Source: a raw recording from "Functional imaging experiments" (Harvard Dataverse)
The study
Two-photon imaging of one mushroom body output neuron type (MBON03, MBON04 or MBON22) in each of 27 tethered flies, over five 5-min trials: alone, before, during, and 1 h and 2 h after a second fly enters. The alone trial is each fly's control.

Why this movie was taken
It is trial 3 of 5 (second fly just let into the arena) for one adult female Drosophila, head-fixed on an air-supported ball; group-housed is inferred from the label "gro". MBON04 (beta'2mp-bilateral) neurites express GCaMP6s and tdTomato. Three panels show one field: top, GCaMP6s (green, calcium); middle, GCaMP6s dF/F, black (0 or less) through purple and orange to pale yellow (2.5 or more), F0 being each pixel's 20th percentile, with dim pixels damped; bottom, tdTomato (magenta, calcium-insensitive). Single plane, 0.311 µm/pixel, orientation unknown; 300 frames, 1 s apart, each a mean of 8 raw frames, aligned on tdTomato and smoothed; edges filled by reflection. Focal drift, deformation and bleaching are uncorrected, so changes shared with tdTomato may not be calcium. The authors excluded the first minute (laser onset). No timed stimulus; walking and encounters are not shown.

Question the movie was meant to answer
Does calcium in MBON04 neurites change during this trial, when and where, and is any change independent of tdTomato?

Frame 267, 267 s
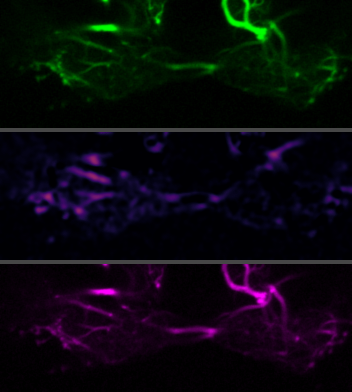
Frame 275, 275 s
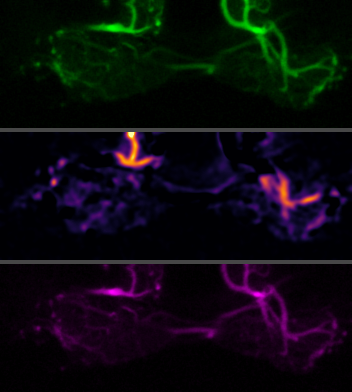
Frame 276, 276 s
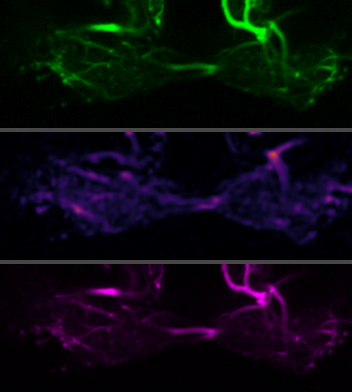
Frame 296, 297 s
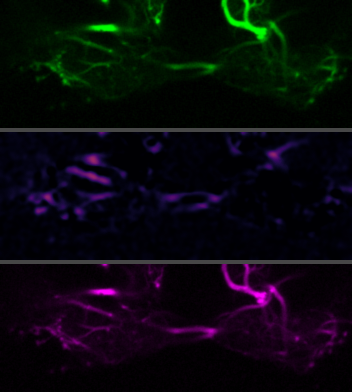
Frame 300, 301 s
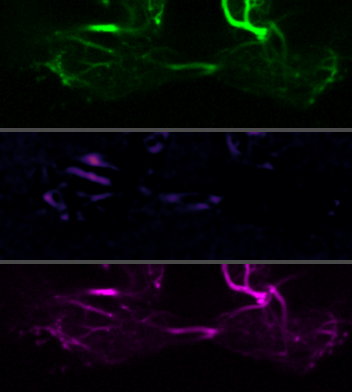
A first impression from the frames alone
One long, two-crested bilateral calcium bout of about 25 s, unlike the earlier rises lasting seconds. Seen: diffuse dF/F fills both arbors by about 270 s, stays raised through a large depth shift at 275 s (clear at 274, 275 and 276 s), dips near 283 s, crests again by 292 s, then is nearly gone at 297 s and gone at 301 s with little tdTomato change. By the notes it is larger and longer than any bout in this fly's other four trials. Inference: GCaMP6s alone would decay within seconds, so input is probably sustained or repeated, or the cell enters a persistent depolarized state. It could follow prolonged contact, a behavioural state or spontaneous input; the movie shows none of these.

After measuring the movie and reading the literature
A real calcium bout, but not clearly unusual
In the last half-minute of this recording, calcium in both halves of a fly memory-centre output neuron rose about 10-20% in two peaks over some 26 seconds while the structural marker stayed flat, but whether this is longer than the neuron's usual fluctuations depends on where the cut-off is set.

MBON04 is a bilateral mushroom-body output neuron. The claim was a single long calcium bout near the end of the trial in which another fly had just entered, larger and longer than anything in this fly's other four trials. The tests that would establish a cause, alignment with walking and encounters and a count over other flies, cannot be run here. The test of uniqueness could be run, and came out against the claim.

The calcium change is real. The fine-neurite ratio rises at about 268 s, crests at 269-276 s, sags, crests again near 289-292 s, then drops within about 6 s to the lowest value of the analysed part of this trial. tdTomato in the same pixels moves by about 1%. The rise survives comparison with frames of closely similar tdTomato image, regression on tdTomato components, and background subtraction. Depth-matched maps show green filling both arbors, crossing fibres and the descending process, with nearly blank magenta maps. Isolated bright spots in single dF/F frames are mostly plane shifts.

It is not clearly exceptional. At a threshold of 0.08 it lasts 26-27 frames, against at most 15 (raw) or 17 (depth-matched) in 4 of 4 other trials. At 0.05 the alone trial has a 44-frame run (raw) and the before trial 46 (depth-matched), and at 0.10 the before trial's longest run, 14-15 frames, exceeds this one's 13. Its peak is lower than one at 128 s in the same trial and about equal to the before trial's. A planted plateau of this size was recovered in only 55-70% of positions, so its absence elsewhere is weak evidence. Surrogates are mixed: about 1% for this trial, 5-15% allowing for five trials, and 0 of 4,000 using the bout-free spectrum, all at a threshold chosen after viewing.

Processing could shape but not create it. Averaging 8 raw frames can blend planes within one second, as at 275 s, and the per-pixel 20th-percentile F0 exaggerates plane shifts in dF/F; neither makes a 20-s green-only rise over both arbors. A single plane and a recording that stops at 301 s limit what is known of its extent and of the final dip. Calling it one bout or two depends on the threshold.

Because the signal can fall 0.3 log units in 6 s, continued or repeated drive is a fair inference. A persistent depolarised state and a social cause are untested. The nearest opened work is walking-linked brain-wide activity (PMC10168698); PMC4416108 covers odour responses of this neuron class. The record does not mention the bout and the source paper was not found.

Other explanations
Form of the signal.
(a) Focal shift or deformation as sole cause. For: a depth shift at 275 s lies inside the bout. Against: survives depth matching, tdTomato maps nearly blank, jumps at 202 and 251 s do not imitate it. 3%.
(b) Laser power or light leak. Against: tdTomato flat, background green not raised during the bout, background subtraction changes little. 1%. (After 295 s background rises slightly in both channels; the final dip survives subtraction.)
(c) Distinct persistent depolarised state. For: incomplete return between crests; no-bout surrogates. Against: trough within ordinary range, length not unique across thresholds, no voltage data. 8%.
Cause of the drive, a separate question, none tested here.
(d) Prolonged contact or another social event. For: second fly present; alone trial has no such run at 0.08. Against: alone trial has a 28-frame run at 0.06 depth-matched and 44 frames at 0.05 raw; one event. 15%.
(e) Walking or arousal. For: brain-wide rise in walking (PMC10168698). Against: not aligned to any ball data here. 40%.
(f) Spontaneous or unidentified input. For: similar rises in all trials, including alone. Against: nothing tested. 45%.

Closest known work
Nearest opened: PMC10168698 (passages only). Same: unstimulated bouts of raised activity in tethered flies, there tied to walking. Differs: MBON04 not resolved in the passages read; no second fly.
PMC4416108 (passages only): two-photon GCaMP6m in M4beta' / MBON-beta'2mp. Same: same or closely related neuron class. Differs: 5-s odour pulses, no long spontaneous bouts in the passages read.
PMC5800849 (passages only): minutes-long activity in aSP13 dopamine neurons after M6 activation, and M6 itself not persistent. Differs: other neurons, male courtship, ex vivo. It gives no support to intrinsic MBON persistence.
PMC7582864 (abstract only): mushroom-body gamma lobe active with social experience. Differs: other cells.
PMC7606933 (abstract only): bumblebee mushroom-body extrinsic neurons follow behavioural state. Differs: other insect.
Left as new: only a description of one unstimulated bilateral bout in MBON04 neurites.

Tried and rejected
Rejected as causes of the rise: depth shift, light leak, duplicated frames. Rejected as a claim: uniqueness of length, which fails at thresholds 0.05 and at 0.10 or above. Slope-based ratio (noisier): existence agrees, but at 0.08 this bout is 15 frames, behind a 22-frame run at about 154 s and a 17-frame run in the alone trial. Sensitivity: a 26-frame plateau of 0.12 added to the other trials was recovered as 20 or more frames in 14, 14, 14 and 11 of 20 positions, so the 0.08 test can miss such a bout in 30-45% of positions and absence elsewhere is weak evidence. Quadratic baseline that excluded the bout inflated it to 0.26, against 0.20 with a linear one. Bright-pixel ratio: same shape, peak about 0.055, possibly compressed by saturation. No left-right delay at 1 s. Another fly: refused. Behaviour alignment: cannot be run here.

